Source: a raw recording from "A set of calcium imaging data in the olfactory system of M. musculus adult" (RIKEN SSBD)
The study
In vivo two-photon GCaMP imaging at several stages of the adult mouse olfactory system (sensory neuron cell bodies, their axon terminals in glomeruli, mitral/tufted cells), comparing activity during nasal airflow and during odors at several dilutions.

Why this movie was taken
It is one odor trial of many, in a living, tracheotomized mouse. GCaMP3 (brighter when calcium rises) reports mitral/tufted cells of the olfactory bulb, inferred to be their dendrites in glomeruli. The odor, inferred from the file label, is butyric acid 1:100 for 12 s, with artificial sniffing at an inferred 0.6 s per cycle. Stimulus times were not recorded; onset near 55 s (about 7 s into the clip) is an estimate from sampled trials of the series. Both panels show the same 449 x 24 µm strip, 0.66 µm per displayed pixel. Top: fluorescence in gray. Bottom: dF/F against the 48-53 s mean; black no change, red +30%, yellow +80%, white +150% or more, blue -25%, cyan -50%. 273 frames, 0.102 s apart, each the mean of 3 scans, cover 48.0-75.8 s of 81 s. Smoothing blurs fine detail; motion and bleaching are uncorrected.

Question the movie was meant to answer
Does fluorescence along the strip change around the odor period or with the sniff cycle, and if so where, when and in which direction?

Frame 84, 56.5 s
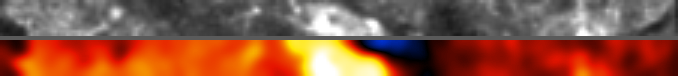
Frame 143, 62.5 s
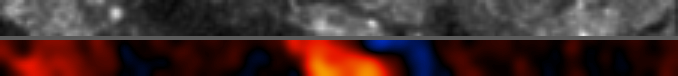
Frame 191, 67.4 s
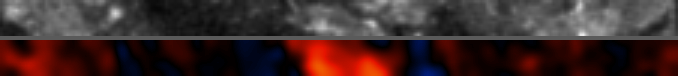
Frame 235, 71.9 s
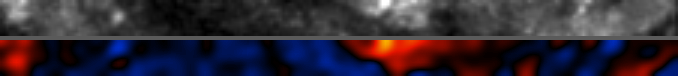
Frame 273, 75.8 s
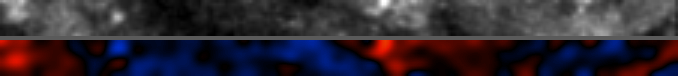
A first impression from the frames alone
Fast off-response that begins before the neighbor has shut off and is larger on the second sniff. The bright neuropil goes from about +3% at 67.4 s to about +50% at 67.7 s, while the tuft is still decaying, and reaches about +60% at 68.3 s. This is faster and several times larger than any of its airflow pulses before odor, and it precedes the main tissue slide (68.8-70.5 s). Established knowledge: simple post-inhibitory rebound usually weakens quickly, and release from lateral inhibition should follow the neighbor's decay. An early start and a larger second pulse may point instead to an off-response of its own sensory axons to odor removal, or to odor-silenced sensory neurons recovering from adaptation to airflow. This is inference, because GCaMP3 decay in the tuft lags the true end of its spiking.

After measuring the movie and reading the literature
Odor-silenced patch rebounds as its neighbor stops
In all four trials of one field in one mouse, a patch of smell-circuit tissue dimmed by an odor became brighter than before about one sniff after its odor-excited neighbor's last large burst, and the first reader's evidence that the rebound began early and grew on the second sniff did not hold up.

First, what could not be tested. There is no sensory-terminal imaging, no stimulus or flow trace, and no no-odor control. Every trial is the same field, odor and dose. Cause is therefore inference.

The patch beside the odor-excited tuft is quiet during butyric acid and flares when the odor ends, in four of four trials of one field. In the main movie it climbs from -6% to +68% within 0.3 s. The strip drifts in different directions, or hardly at all vertically, yet the jump is always there, and most suppressed pixels are also rebounding pixels. Scan averaging cannot create a jump of this size, and motion is unlikely to; slight clipping would only lower the peaks.

The argument built on it does not hold. The tuft's fluorescence is near half of its last peak when the patch rises, but that is indicator decay. Deconvolved, tuft drive is 10% or less of its burst peak when the patch's raised drive begins, in four of four trials. Order within about 0.2 s is unresolved. Against a clean handover, the tuft lobe next to the patch may keep 8-24% of its drive in that cycle with faster assumed decay, the left region keeps 41-48% in the main movie, and patch drive in the tuft's last cycle looks slightly raised in three trials until bins follow the patch's own phase. Calling the rebound sniff the first clean sniff is an inference.

The second fluorescence peak is larger in four of four, but its drive is clearly larger only in the main movie, by 5-31%; in two trials it is smaller and in one it depends on the bins. The reader's refuting condition is met for onset, but not for strictly monotonic decay: in FOV1_1 the third sniff is 1.01-1.16 of the first.

What is seen is a return to the old airflow phase (0.86-0.89 versus 0.85-0.90 cycle) on a raised mean that subsides over seconds. Sniff amplitude grows 1.04-1.4 times in the patch and shrinks in the tuft and dark zone in four of four, which argues against a general flow increase at the valve.

Release of an odor-suppressed glomerulus, with recovery from adaptation, is the likeliest account. Odor and neighbor stop together, so sensory axons and local inhibition cannot be told apart. Glutamate imaging favors an input share (PMC8059884); the nearest paper favors release of inhibition (PMC13066794).

The phenomenon is known: PMC13066794 describes anticorrelated OFF responses and rebound after suppression in mouse M/T glomeruli, and PMC3578271 rebound firing of inhibited juxtaglomerular neurons. The likely source paper could not be opened. What remains is sniff-resolved timing in one patch.

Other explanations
Sources within the account above (shares of it): (1) off-response or recovery of the patch's own sensory axons, the first reader's idea, about 0.4. For: unchanged airflow phase, seconds-long duration, PMC8059884. Against: no terminal recording; its two arguments (early start, larger second pulse) do not hold. (2) Release from local or lateral inhibition, about 0.35. For: rebound follows the main tuft's last burst 4/4. Against: the adjacent tuft lobe may keep 8-24% drive in that cycle at tau 0.25-0.35 s; odor ends at the same time. (3) Both, or feedback, about 0.25.
Outside it: (4) Valve pressure or flow change at odor offset, about 0.1. Tested indirectly: post/pre sniff amplitude grows slightly in the patch (1.04-1.4x), but falls in the dark zone 4/4 (21.6/20.2/20.1/21.0 to 12.5/13.1/10.0/7.5%), in the tuft 4/4 and in the left region 3/4; it rises there in the main movie (3.2 to 4.4%). A general flow increase is not supported; a local one is not excluded without a flow trace. (5) Focus shift or motion, about 0.03: repeats with either direction or no vertical drift; depth was not measured, and the main movie's pattern after 69 s is distorted by its slide. (6) Unspecified, about 0.17.

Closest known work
NEAREST, PMC13066794 (opened in part): two-photon imaging of mouse M/T glomerular dendrites; ON and OFF population patterns anticorrelated, rebound excitation after suppression, persistent OFF activity, proposed as release of inhibition. Same phenomenon. Differs: mesoscale imaging, 5 s odor, many glomeruli; no sniff-by-sniff timing in the parts read. Left as new: only the sniff-resolved order in one patch. PMC3578271 (opened in part): juxtaglomerular neurons with OFF responses, and odor-inhibited neurons with rebound firing in 4/7; different cells. PMC8059884 (opened in part): suppressed M/T calcium nearly always accompanied by suppressed glutamate input; bears on mechanism; no off-rebound in the passages read. PMC6397952 (opened in part): M/T spikes signal concentration change within one sniff; not odor removal after 12 s. PMC5719977 (opened in part): mitral adaptation to backgrounds; no off-rebound in the passages read. PMC7335155 (opened in part): OSN antagonism; mentions inhibitory OSN responses, more easily detected in glomeruli.

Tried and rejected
Motion as the cause: rejected. Start before neighbor's end: not supported after deconvolution. Growing second pulse: not established in 3/4. Added for this version: tau 0.25-0.5 s for patch and tuft; patch zero level set three ways at each tau in the two trials printed in full (FOV1_1, FOV1_2) and in part for FOV1_4, which moved second/first by 0.09 or less; bins shifted by 0.12 and 0.25 cycle; a second tuft lobe; sniff amplitude in other regions; clipping. The first version said the zero level did not affect order before that was printed; it now has been. A check output was cut off and the missing FOV1_4 and FOV1_5 values were re-run in a check, without the alternative zero levels for FOV1_5. Registration is rigid and in-plane; map edges are padding; dim-zone ratio maps are inflated by small baselines. Processing: each frame averages 3 scans (0.1 s), and central differences add another 0.1 s, so order within about 0.2 s is unresolved. Averaging and the 4 um display blur cannot create a jump of 50-80% at one place in 4/4 trials, and traces come from the gray panel, not the blurred map. The clip ends at 75.8 s, so full recovery is unseen, and the patch is cut by the strip's top edge.

